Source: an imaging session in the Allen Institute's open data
# A creeping eye rewrites V1's answer to an unchanging sequence, and LM holds steadier

A mouse sat almost motionless while the same four gratings passed before it more than a thousand times. The experiment was built to ask whether visual cortex learns such a sequence and objects when it is broken. In this animal it showed little sign of either. Yet its primary visual cortex (V1) kept changing its response, in a cycle of about half a minute.

The cause was the eye. It crept sideways, jumped back and crept again, and those few degrees changed which V1 cells answered a grating more than a quarter of an hour of repetition did. The neighbouring lateromedial area (LM), recorded at the same time, was less disturbed. V1 held a second surprise: after a second of blank screen, it was busier than when drifting stripes then appeared.

## The circuit and the experiment

V1 receives the retinal image by way of the thalamus, chiefly in layer 4. Many of its cells are known to care exactly where light and dark stripes fall in their receptive field, the patch of the scene that drives them. LM is one of V1's main targets and pools over larger patches. Predictive theories propose that such areas learn what comes next and signal departures from it.

The mouse was a four-month-old male, head-fixed on a running disc, with no task or reward. This session is labelled the first of its series. Its neurons carried the calcium indicator jGCaMP8s, tethered to ribosomes to confine it to cell bodies. The line labels neurons broadly, so excitatory and inhibitory cells are mixed. For 74 minutes, 1,300 cells in V1 and 997 in LM were imaged about nine times a second, at four depths per area, from about 60 to 430 µm.

The sequence consisted of gratings drifting at 90°, 45°, 0° and 45°, then grey, each lasting 0.27 s. Here 0° means vertical stripes moving sideways. It ran 1,248 times in 28 minutes, and in 140 of those the third grating was replaced. Single gratings in 14 directions came before and after. Later came gratings in random order, at irregular intervals or with prerecorded motion, a noise film, and small patches to map receptive fields. The mouse ran for 6% of the session and under 3% of the sequence, so this is mostly a portrait of quiet wakefulness.

## A few degrees of gaze change which V1 cells respond

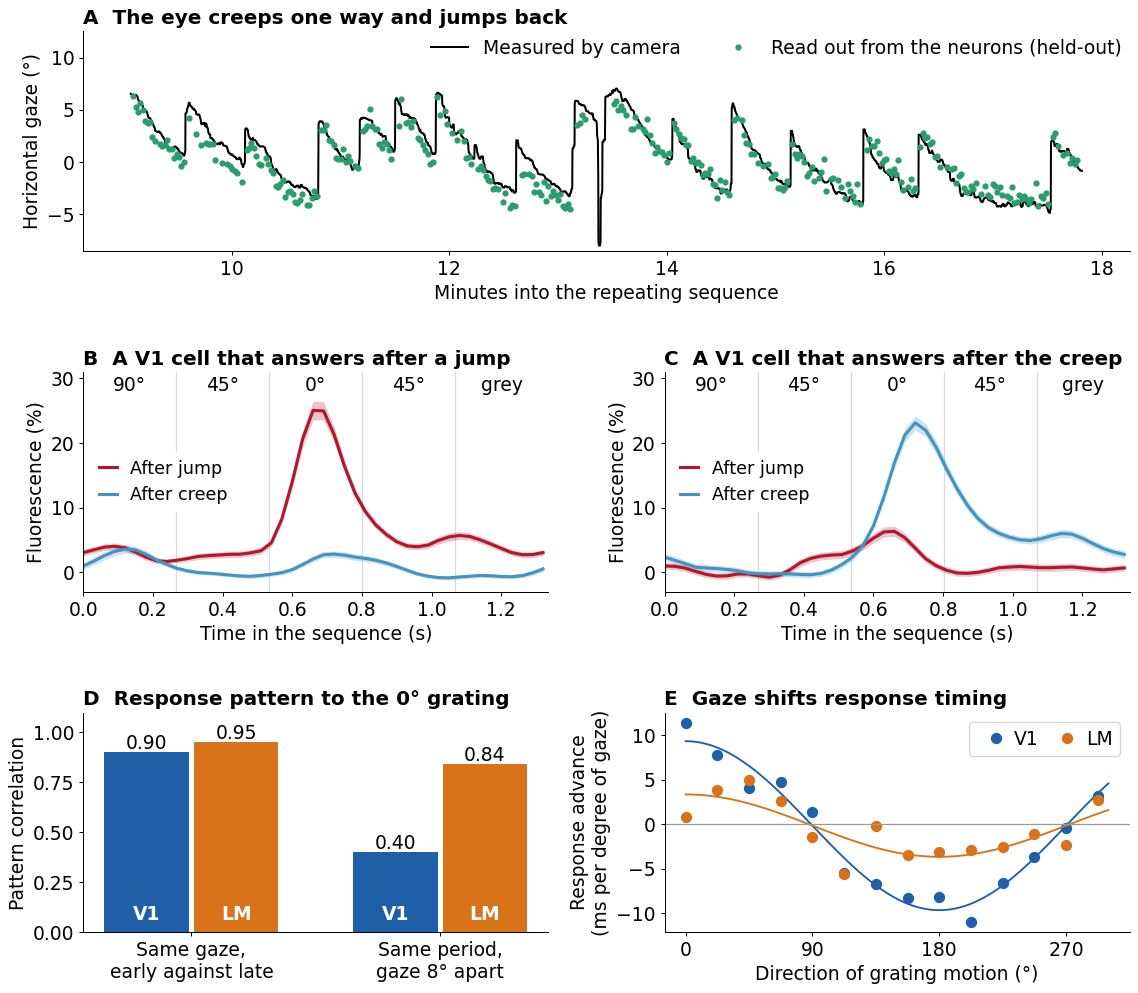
During the sequence the eye traced a sawtooth spanning about 10° (panel A). It crept steadily one way, then reset with a jump of about 5°, typically every 32 s. All 38 jumps made while the mouse sat still went in the same direction. These angles are calibrated from how far the cells' receptive fields moved with the eye.

Gratings nudged it. A single 0° grating moved the eye about 0.45°, the opposite direction moved it back only 0.1°, and a blank did almost nothing. This resembles the optokinetic reflex, whose brainstem centres are known to favour one horizontal direction (Nature Communications 2023, PMC10733370). But a grating specified as stationary also moved the eye, by about 0.35°, and the creep did not need the sequence. It ran at 0.17° a second there, 0.09 to 0.16° among gratings in 14 directions and 0.18° during the film. The eye may partly be relaxing towards a resting position after each jump.

V1 followed the sawtooth. After allowing for pupil size and elapsed time, 59% of its cells varied with gaze, where chance would give 1%. At 331 µm, probably layer 4, the figure was 77%. Of 66 V1 cells selective for the 0° grating, 74% changed their inferred firing at least twofold between the two ends of the sawtooth, about 8° apart. Chance gave 3%. Some answered only after a jump and others mainly after the creep (panels B and C show strong examples).

Across the population, the pattern evoked by the 0° grating correlated at 0.90 between the first and second halves of the sequence, provided gaze was the same. Within the same half, but with gaze 8° apart, it correlated at only 0.40 (panel D). The recorded cells together reported eye position on held-out stretches with a median error of 0.8°, accounting for 86% of its variance. Thirty cells from the 331 µm plane accounted for 64%.

Arousal is a serious rival, since the pupil tended to be wider after a jump and behavioural state is known to mimic drift in visual responses (eLife 2022, PMC9481246). But with pupil size matched, 70% of the same cells still changed twofold.

The timing of responses points to geometry. If the eye is displaced, a moving stripe reaches a receptive field earlier or later, and the effect must reverse when the motion reverses. It did. V1 responses shifted by about 9.5 ms per degree of gaze for sideways motion, half the 20 ms that geometry alone predicts. They shifted in opposite senses for opposite directions, and hardly at all for vertical motion (panel E; correlation with the predicted cosine, 0.98). Neither arousal nor movement of the brain would produce that pattern.

The probable mechanism is simple. Each grating began with its stripes in the same place and lasted only about half a cycle. An 8° shift is a third of the 25° stripe spacing, enough to decide whether a cell's favoured stripe passes over it at all. As expected, the 90° grating, with horizontal stripes, was least affected (pattern correlation 0.76). Gaze could also be read during the grey interval. That may be calcium lingering from the previous grating, but a separate eye-position signal is not excluded.

## LM partly tolerates the same displacement

LM received the same shifting image and kept a more constant pattern. Its response to the 0° grating correlated at 0.95 across time and still at 0.84 across the 8° change in gaze. Weighting weak and strong cells equally narrowed the gap only a little, giving 0.72 in LM against 0.35 in V1. The sharpest contrast lay at almost the same depth, near 330 µm, where the correlation across gaze was 0.88 in LM and 0.29 in V1.

The tolerance was partial. Gaze measurably affected 43% of LM cells, and 46% of its 82 cells selective for 0° changed twofold. LM alone reported eye position almost as well as V1, accounting for 81% of its variance against 83%. But LM's responses shifted in time by only 3.5 ms per degree, and its receptive fields were about 1.6 times as wide as those in V1.

This is what one expects if an LM cell sums V1 inputs that agree about direction but differ in preferred stripe position. When the eye moves, one input takes over from another and the sum changes little. That wiring is an inference. The two imaged patches looked at parts of the screen about 24° apart, so these particular V1 cells were probably not the main suppliers of these LM cells.

## V1 bursts on a blank screen, and a drifting grating can quiet it

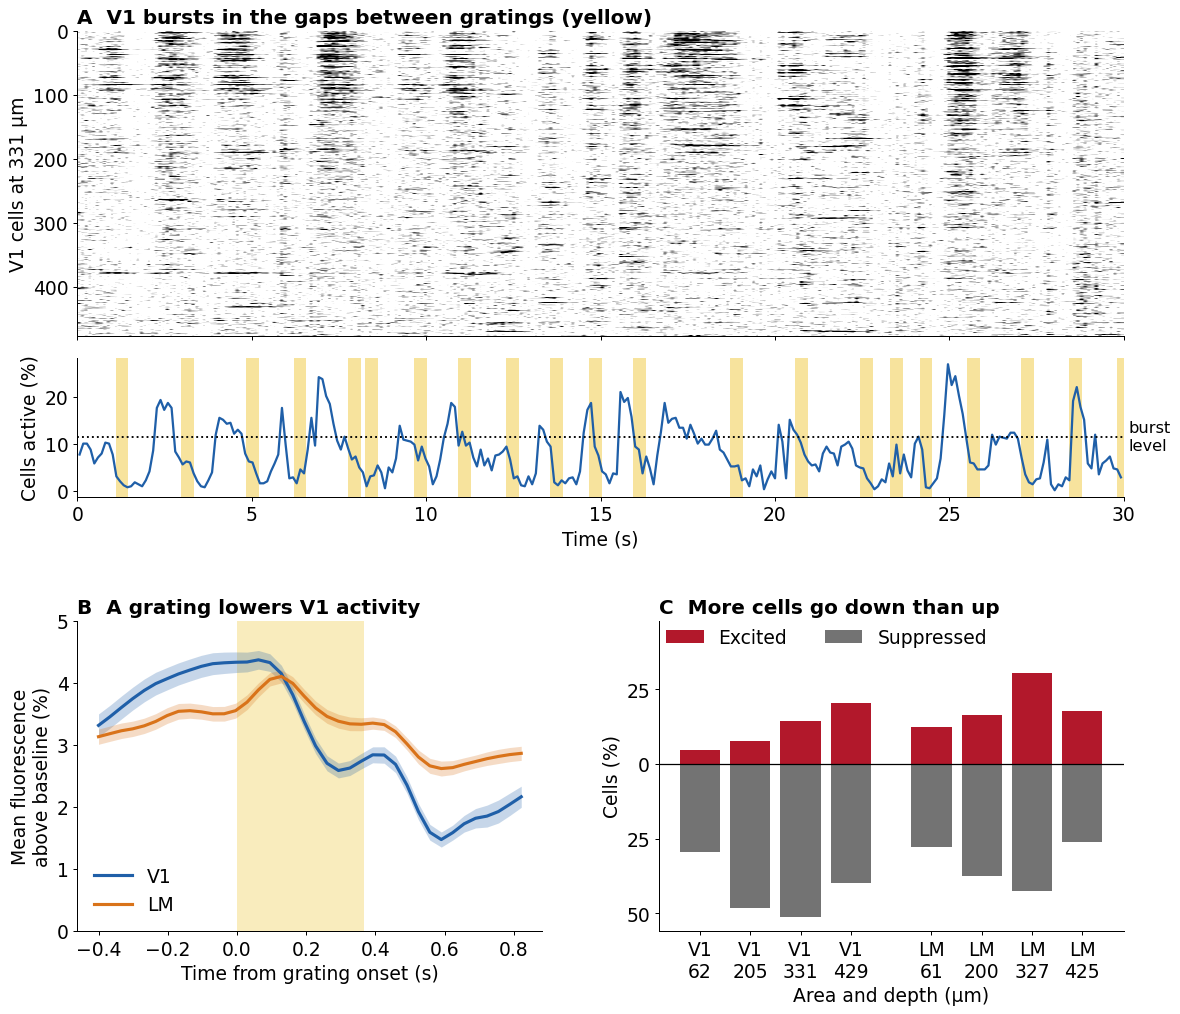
When gratings came at irregular intervals, V1 filled the gaps with collective bursts (panel A). A burst here means more cells active together, for at least 0.2 s, than independent cells would manage one time in a thousand. At 331 µm there were 26 a minute. A typical one lasted 0.3 s and involved a third of the 477 cells, about twice the usual share. In equal-sized samples, the number of active cells varied seven times as much as independence predicts, against about twice as much in LM at that depth. LM at 200 µm burst about nine times a minute.

The bursts ran through the depth of V1, whose other planes correlated with this one at 0.53 to 0.84, the highest perhaps inflated by simultaneous scanning. The LM planes correlated with it at only 0.21 to 0.44. Bursts bore no clear relation to pupil size, eye speed or small movements of the disc. They were twice as large in cell bodies as in the surrounding neuropil, the mesh of axons and dendrites.

A grating cut them short. Bursts occupied 36% of the time once the screen had been grey for half a second, but only 5% of the time late in a grating. Relative to the preceding grey, the 0° grating suppressed 45% of V1 cells and excited 13%. In LM it suppressed 34% and excited 19% (panel C).

Compared with equally long gaps in which no grating arrived, V1's mean calcium signal fell by 40% and its inferred firing by half. LM's fell by 11% and 23%. A second dip followed about 0.2 s after the grating vanished (panel B).

The quieting was not general. After only a third of a second of grey, all 14 directions lowered V1's inferred firing relative to blank trials, by 20 to 44%, but that measure blurs in the later dip. Fluorescence was on average unchanged, with 0° the most suppressive direction, and excited and suppressed cells were about equally common. A stationary grating raised V1's fluorescence signal by about 30%.

Large gratings are known to engage suppression from beyond the receptive field in mouse V1 (Nature Communications 2025, PMC11947450). A plausible reading is that the resting network ignites itself through recurrent excitation, and that a screen-filling drifting grating recruits enough inhibition to stop it while a well-matched minority fires through.

The bursts may instead be partly a rebound from the previous grating, since the session had no long blank period to tell the two apart. Nor did stimulation abolish them: they continued at 19 a minute during the sequence and 8 a minute during the film.

## The best cells to listen to lie at different depths in the two areas

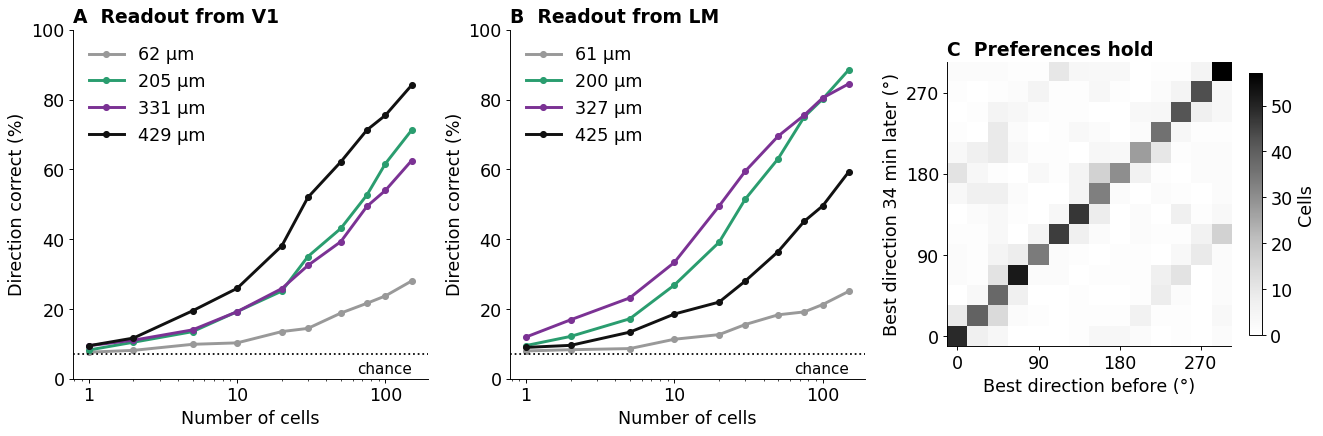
Clear single events were rare and brief. The median cell produced 3.4 calcium transients a minute that stood well above its noise, each raising fluorescence by about 43% and lasting 0.23 s at half height. The busiest tenth of cells produced 30% of them. Any one direction excited about 13% of cells. In all, 66% were tuned, favouring some gratings over others, but only about 30% clearly told opposite motions apart.

Together the cells identified which of 14 directions had been shown on 98% of single trials, even when the readout was trained on trials half an hour away. Chance is 7%. Reaching 50% took about 20 randomly chosen cells in LM at 327 µm, and about 30 in LM at 200 µm or in V1 at 429 µm. It took about 70 to 80 in V1's two middle planes and about 100 in the deepest LM plane.

Near the surface, only about a third of cells were tuned in either area, and 150 of them did not reach 30%. Responsiveness is known to rise with depth in mouse V1 (eNeuro 2020, PMC7092962). Matching cells for how often they produced transients left the same two planes at the bottom, and kept LM at 327 µm and V1 at 429 µm on top.

Thus V1's presumed input layer was a fairly poor source of direction, cell for cell. My guess is that its bursts and its sensitivity to gaze both act as noise for that purpose. The LM plane at the same depth looked like different tissue, with fewer than half as many cells and larger ones, about 18 µm across against 13. It may already be upper layer 5, so equal depth need not mean equal layer.

## Preferences survive 1,248 repetitions

Of 1,063 cells clearly tuned before the sequence, 85% preferred an orientation within 22.5° of the original 34 minutes later, against 37% by chance. Just over half kept exactly the same direction (panel C above). Tuning curves agreed at 0.73 within a test period and 0.64 across the two, so there was some change.

Nor did the responses wear out. Cells preferring the sequence's gratings responded in its last quarter at 93 to 99% of their strength in the first. Individual cells were less constant than that average. Among the V1 cells selective for 0°, 42% changed twofold between those quarters, which may partly reflect gaze or a focal drift of about 10 µm.

One result looked like learning. After the sequence, cells preferring 45°, the most frequent grating, responded at 0.73 of their earlier strength, while cells preferring absent directions rose to 1.19. But four of the session's first six gratings happened to be 45°, and the cortex responded unusually strongly in those opening seconds. Without the first minute the ratio became 0.90, with a 95% interval of 0.66 to 1.20. Cells preferring 90°, also in the sequence, grew stronger.

Lasting adaptation specific to the sequence is therefore not established. Presumably the feedforward wiring that sets tuning changes little in half an hour, and brief gratings leave cells time to recover.

## A broken sequence is reported mostly as what appeared

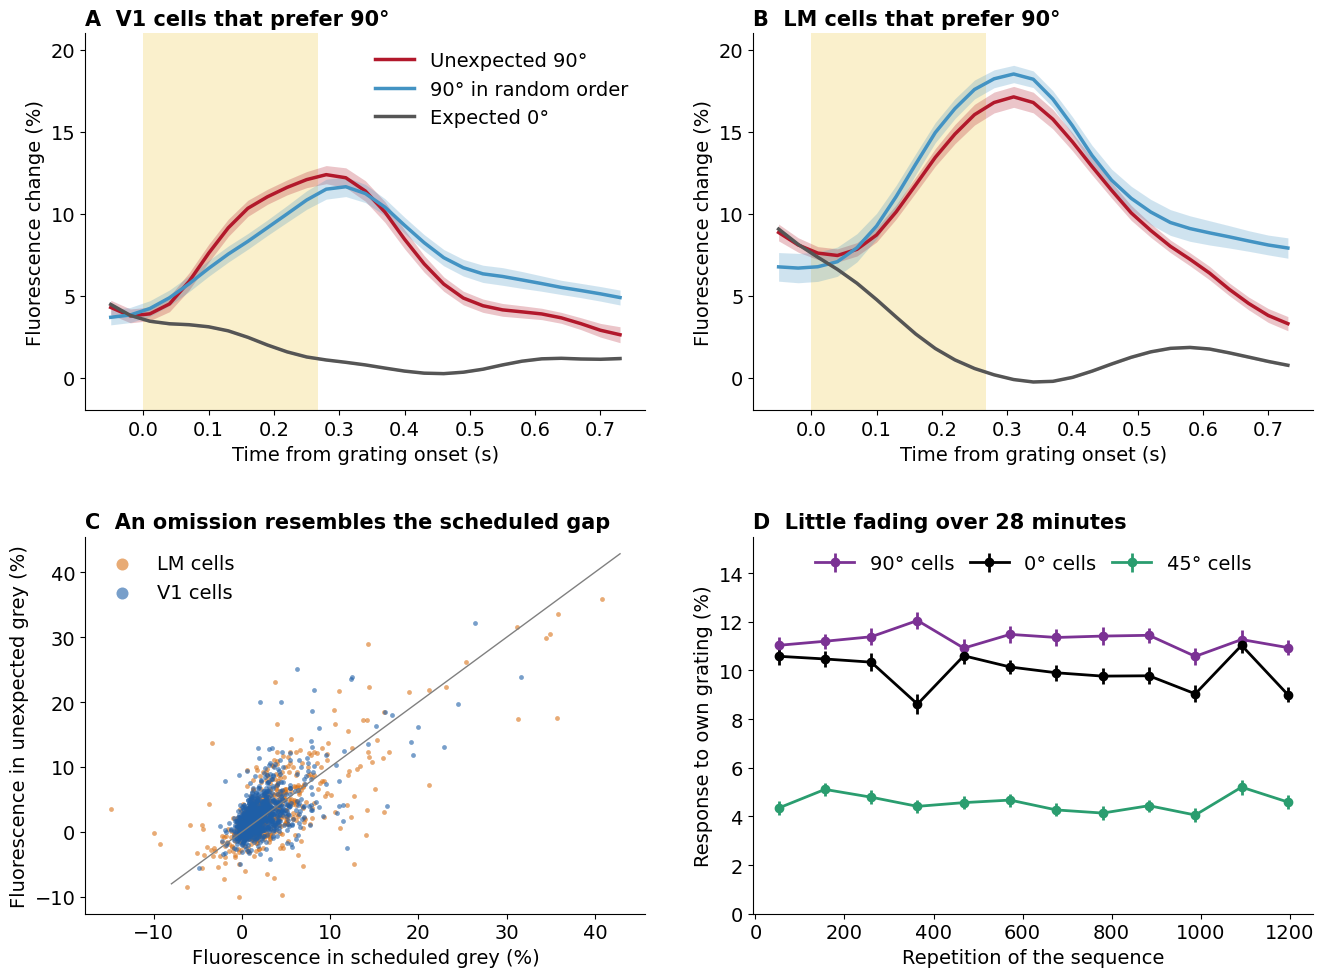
Against steady responses to the expected gratings (panel D), replacing 0° with 90° raised activity in 14% of cells. Largely the same cells distinguished those two gratings when the order was random and nothing could be expected (correlation across cells, 0.87). In cells chosen independently for preferring 90°, the unexpected grating evoked 1.14 times the random-order response in V1 (interval 0.98 to 1.32) and 0.93 times in LM (0.81 to 1.06; panels A and B). The random order came later, at unmatched gaze, so a modest boost is not excluded.

In V1 at 205 µm the ratio was 1.24 in fluorescence and 1.44 in inferred firing. Upper layers are where theory puts error signals, but these 25 cells responded just as strongly to the fully expected 90° grating that opened each repetition. The other replacement grating, a repeat of 45°, lowered overall activity.

An unexpected grey gap evoked a pattern like that of the scheduled one (correlation 0.72, where noise alone would allow 0.90; panel C). About 6% of cells were more active in it and 3% less, largely following differences already present during the preceding grating. Cells tuned to the missing grating did not fill it in. They fired at about a tenth of their usual level, as in the scheduled gap. The 45° grating after the omission evoked 1.5 times its usual V1 response, but only about 1.2 times that to an isolated 45° grating, which suggests recovery from brief adaptation.

A fourth replacement, apparently a uniform flicker, seemed to excite 22% of cells. But the neuropil brightened without delay, suggesting screen light entering the microscope, and only 1.5% of cells passed a strict test against that background. No replacement reliably widened the pupil.

Ordinary tuning and the after-effects of the previous grating could explain most of this. A preprint using similar sequences found signals for an omitted change of grating only after days of training, and no clear signal for substitutions even then (bioRxiv 2024, PMC10849505). This mouse may simply have been too early in that process.

## Cells below the surface stir before a run

Before the film, the mouse made 19 bouts of running, most only a few seconds long. Activity in the two deep LM planes rose ahead of every one. On average it was halfway to its peak 2.2 s before running began, and 1.6 s before the pupil was halfway dilated. The other planes from 200 µm down rose at about the same time, half as much, while the top planes hardly changed.

During running, 25% of cells below the top planes became more active, against 5% within them. Most top-plane cells dimmed slightly, but so did their neuropil. Blood vessels are known to alter two-photon signals during locomotion (eLife 2025, PMC12119086), and the tissue may also have moved, so the dimming should not be read as inhibition.

The early rise probably reflects an arousal or motor-related input. It need not be a plan to run: the mouse began to fidget one to two seconds ahead, and the cells led the first movement of the disc by only 0.5 to 0.9 s.

## What this session adds

These are measurements from one mouse, with one patch of each area, and the layers are inferred from depth and appearance. Within those limits they show a cortex with stable preferences and little sign of prediction, whose responses nonetheless varied widely. V1 reported the stripes where they actually fell on the retina, against a background of its own bursts. LM reported something closer to the grating itself. A V1 cell that falls silent during a repeated stimulus may not have learned anything: the eye may just have moved a few degrees.

